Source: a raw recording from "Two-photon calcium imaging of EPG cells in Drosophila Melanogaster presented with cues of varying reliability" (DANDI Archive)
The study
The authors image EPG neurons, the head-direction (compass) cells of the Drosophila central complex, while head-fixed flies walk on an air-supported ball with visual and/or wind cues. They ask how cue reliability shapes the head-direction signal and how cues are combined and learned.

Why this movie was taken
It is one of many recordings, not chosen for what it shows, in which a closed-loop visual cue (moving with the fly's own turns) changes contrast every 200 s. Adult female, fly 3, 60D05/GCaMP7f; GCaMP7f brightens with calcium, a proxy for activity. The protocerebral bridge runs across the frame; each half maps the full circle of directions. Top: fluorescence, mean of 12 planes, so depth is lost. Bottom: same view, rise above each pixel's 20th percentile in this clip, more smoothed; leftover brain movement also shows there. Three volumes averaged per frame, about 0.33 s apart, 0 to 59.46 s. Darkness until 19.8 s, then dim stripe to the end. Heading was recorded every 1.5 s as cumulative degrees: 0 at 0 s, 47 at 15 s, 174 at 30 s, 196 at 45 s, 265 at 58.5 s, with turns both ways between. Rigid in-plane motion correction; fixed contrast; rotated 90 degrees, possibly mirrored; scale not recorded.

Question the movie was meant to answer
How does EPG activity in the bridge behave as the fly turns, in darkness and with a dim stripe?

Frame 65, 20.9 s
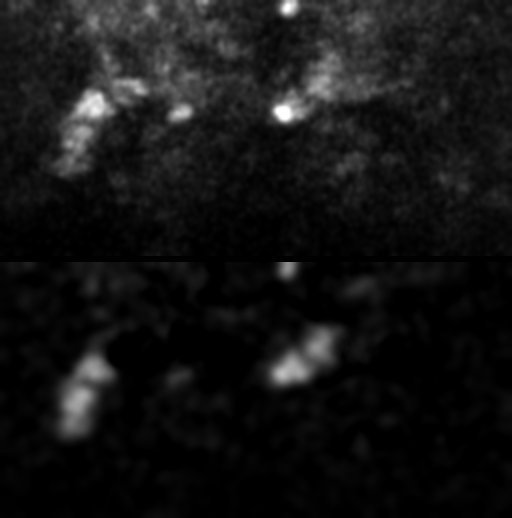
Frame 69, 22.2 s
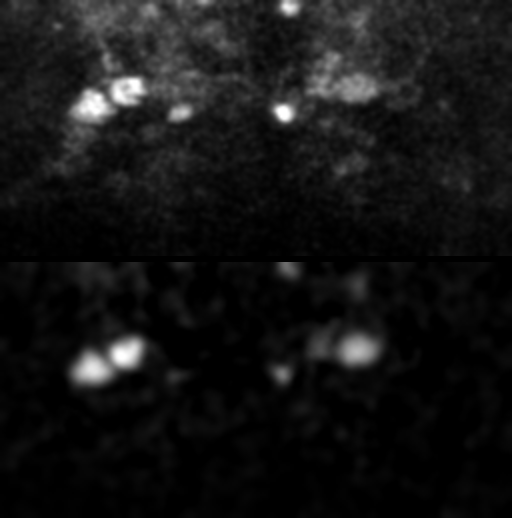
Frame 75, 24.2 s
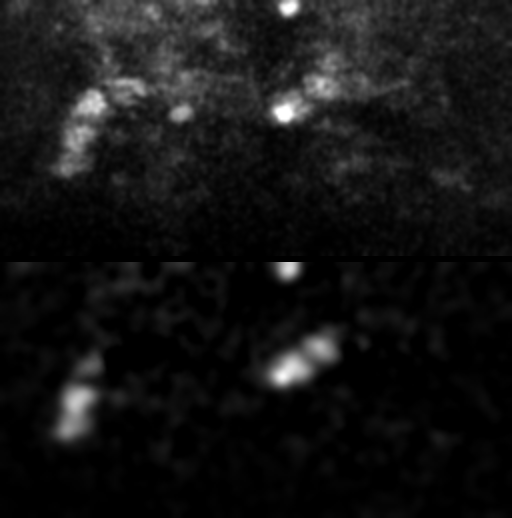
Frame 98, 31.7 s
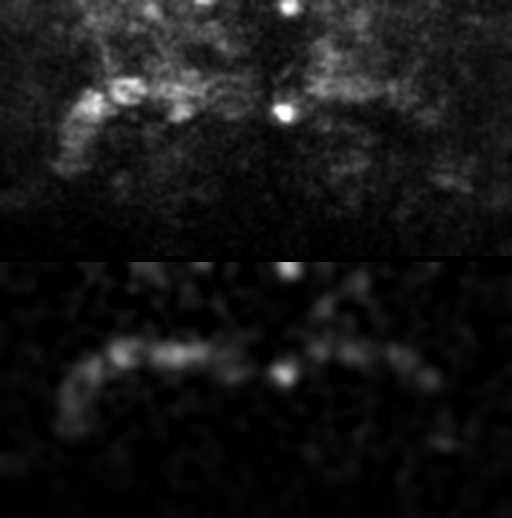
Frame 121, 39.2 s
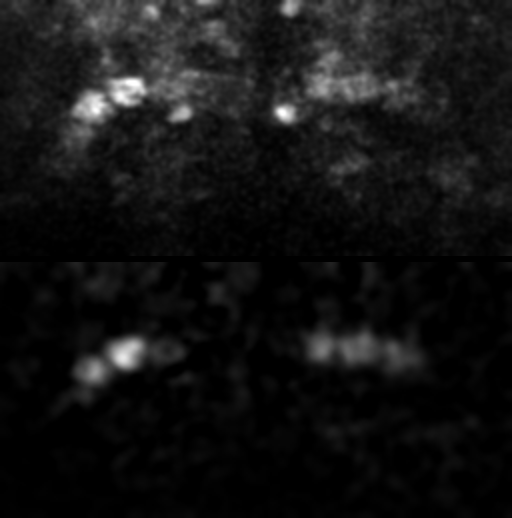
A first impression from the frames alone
The compact bump dissolves into dim activity across most of the bridge before the offset changes. At 31.7 and 34.0 s GCaMP7f is weakly raised along nearly the whole bridge, with no clear paired peak. When a compact bump returns near 35 s its offset from heading has changed. A similar order occurs at 6.5-8.8 s (near-fade, broad at 8.5 s, offset jump) and at 44.1 s (dim, then a sweep past the turn). Loss of confinement may be the moment when the ring attractor can take a new offset. Counterexamples exist: the dim bump at 42.5 s recovered without an evident offset change. A fast rotation blurred by averaging and calcium decay would look similar.

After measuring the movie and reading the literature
Fly compass briefly blurs as its alignment shifts
In one walking fly the usually sharp spot of compass-cell activity twice spread over the whole map for a single frame (about a third of a second) while its alignment with heading shifted by about 80 to 90 degrees, but in six flies most such shifts came without this blurring, so there is no sign that blurring is needed for a shift.

First, what could not be tested: these files average three volumes and give heading every 1.5 s, so a fast turn or hop of the bump within a frame cannot be separated from a true spread of activity. And the test that the gating idea most needs came out against it, as follows.

The compass bump usually spans about 150 degrees and appears once in each half of the bridge. In this fly it does so from 19.5 to 31.5 s, the first 12 s of the dim stripe, with an offset from heading of 48 degrees (resultant 0.97). At 31.7 and 34.0 s it fills the whole ring for one frame each (PVA 0.08 and 0.12). Both bridge halves show this, tissue landmarks do not move, and it survives removing the saturated spot and building the phase map from earlier frames. Activity is spread, not lost: the summed rise does not fall. Between the two frames the bump is compact at another position, so the offset changes during the spell. It then stays at 130-141 degrees until 45 s and is unstable afterwards.

Does loss of confinement permit the change? Persistent offset changes above 60 degrees accompany 7 of 20 weak-bump intervals and 11 of 184 others in six movies. But weak bumps give poor phases. With confident phases on both sides, 0 of 4-5 weak intervals show a change, a small sample that leaves out the focal event. More tellingly, of about 8 changes between stable offsets, in 5 of 6 movies, only 2 coincide with a weak bump, both in this movie. Loss of confinement is therefore not needed for a change.

What were the flat frames? Frame 98 is an unusually good mixture of compact frames just before and after it; frame 105 is borderline and frame 27 is not. A hop, two coexisting bumps and a raised floor remain possible, and volume averaging could have made a hop look like a spread.

The best account, at about even odds, is a spell of poorly constrained heading encoding, with width and stability worsening together. Within this movie they do (rho 0.77, six windows); in the other five flies the relation is weak (rho 0.25, p=0.18), so the claim is limited to this fly, and its cause is untested. The source paper already links wide bumps to poor accuracy, notably among flies in the first dim block, and to easier remapping, and it drops badly fitted time points. Mouse recordings tie a summed-activity gain to reset speed. What is left is one described event.

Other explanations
(1) Gating (loss of confinement lets the offset change): about 10%. For: changes over 60 deg in 7 of 20 weak intervals vs 11 of 184 others (Fisher p=0.0005, ignores autocorrelation); median difference 30 deg, circular-shift p=0.015. Against: p=0.07 without main and 0.058 in main alone; with confident phases on both sides (above 0.2 or 0.25) 0 of 5 or 0 of 4 weak intervals show a change, vs 5 of 163 or 4 of 157. That control is underpowered and removes the focal event itself (end confidence 0.18). At a looser weak-bump threshold of 0.3: 1 of 12 vs 4 of 156, p=0.31. No increase in the following interval in other flies (18 vs 16 deg), though there is in main (58 vs 24 deg). Most telling: of about 8 stable-to-stable offset changes over 60 deg in 5 of 6 movies (overlapping windows merged by eye), only 2, both in main, have PVA below 0.25 at the change.
(2) Poor phase estimates when the bump is weak: likely explains much of the pooled association, as it vanishes in the confidence control; it does not explain the 48 to 130-141 deg change, which averages many samples.
(3) A hop or fast sweep blurred by three-volume averaging and calcium decay: about 35% as the full account of the flat frames. For: frame 98 is a mixture of nearby earlier and later frames better than at any displaced time (residual 0.013; 5th percentile elsewhere 0.026; none as good). Weaker for frame 105 (0.016, p=0.058) and absent for frame 27 (0.187, p=0.42). Against: a pedestal or a sweep fits frames 98 and 105 with residuals of the same order (0.03-0.07); a sweep needs roughly 900 deg/s by my arithmetic; recorded net turning is 30-42 deg per 1.5 s, too coarse to exclude out-and-back turns; low PVA is only weakly tied to fast bump motion. Two coexisting bumps would fit as well as a hop.
(4) Brain motion or focus: under 5%; small axial shifts cannot be excluded because depth was projected.

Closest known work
Nearest: PMC12321575 (opened, passages), the source. Same: wide bump goes with poor heading accuracy and easier remapping. Differs: per block or individual, not a single seconds-long event. Left as new: only the description of one such event with conserved summed signal.
PMC10060160 (opened, passages): mouse thalamic HD cells; summed activity ('network gain') is a second dimension that covaries with reset speed. Differs: here the sum does not fall, only the confinement; other species, cue-shift design.
PMC12724720 (opened, passages, preprint): fly EPG offset is highly variable in darkness, a small subset of flies remap, and deviations between EL and EPG phase occur at low PVA and are put down to measurement noise, as in rival 2.
PMC9584540 (not opened, abstract only): model of multiple bumps.

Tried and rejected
Against my own reading: width and stability do not covary reliably outside main (rho 0.25, p=0.18; other6 -0.49). Against gating: confidence control, next-interval test in other flies, stable-to-stable changes without weak bumps. Against hop/blur as a general account: frame 27 is not a local mixture; adjacent frames alone do not explain frame 98 (0.465 from 97+99). PVA against fast bump motion: rho -0.19, -0.18, 0.08, -0.15, -0.10, 0.32 for main and other2-6. One-bump fits fail, but two-bump, sweep and pedestal fits are not separable. An earlier comparison of mixture residuals with single-frame residuals was unfair (two free weights against one) and is replaced by the displaced-time test. Motion, focus, bright-spot saturation and circular phase mapping checked.
Not runnable here: single volumes, fine heading, whole sessions.
Processing: averaging three volumes could produce or exaggerate the flat frames; plane projection could hide axial motion; the 60-s excerpt was not chosen for this event, but the event was picked because it looked unusual, and a 60-s clip cannot show whether the offset change is rare for this fly.

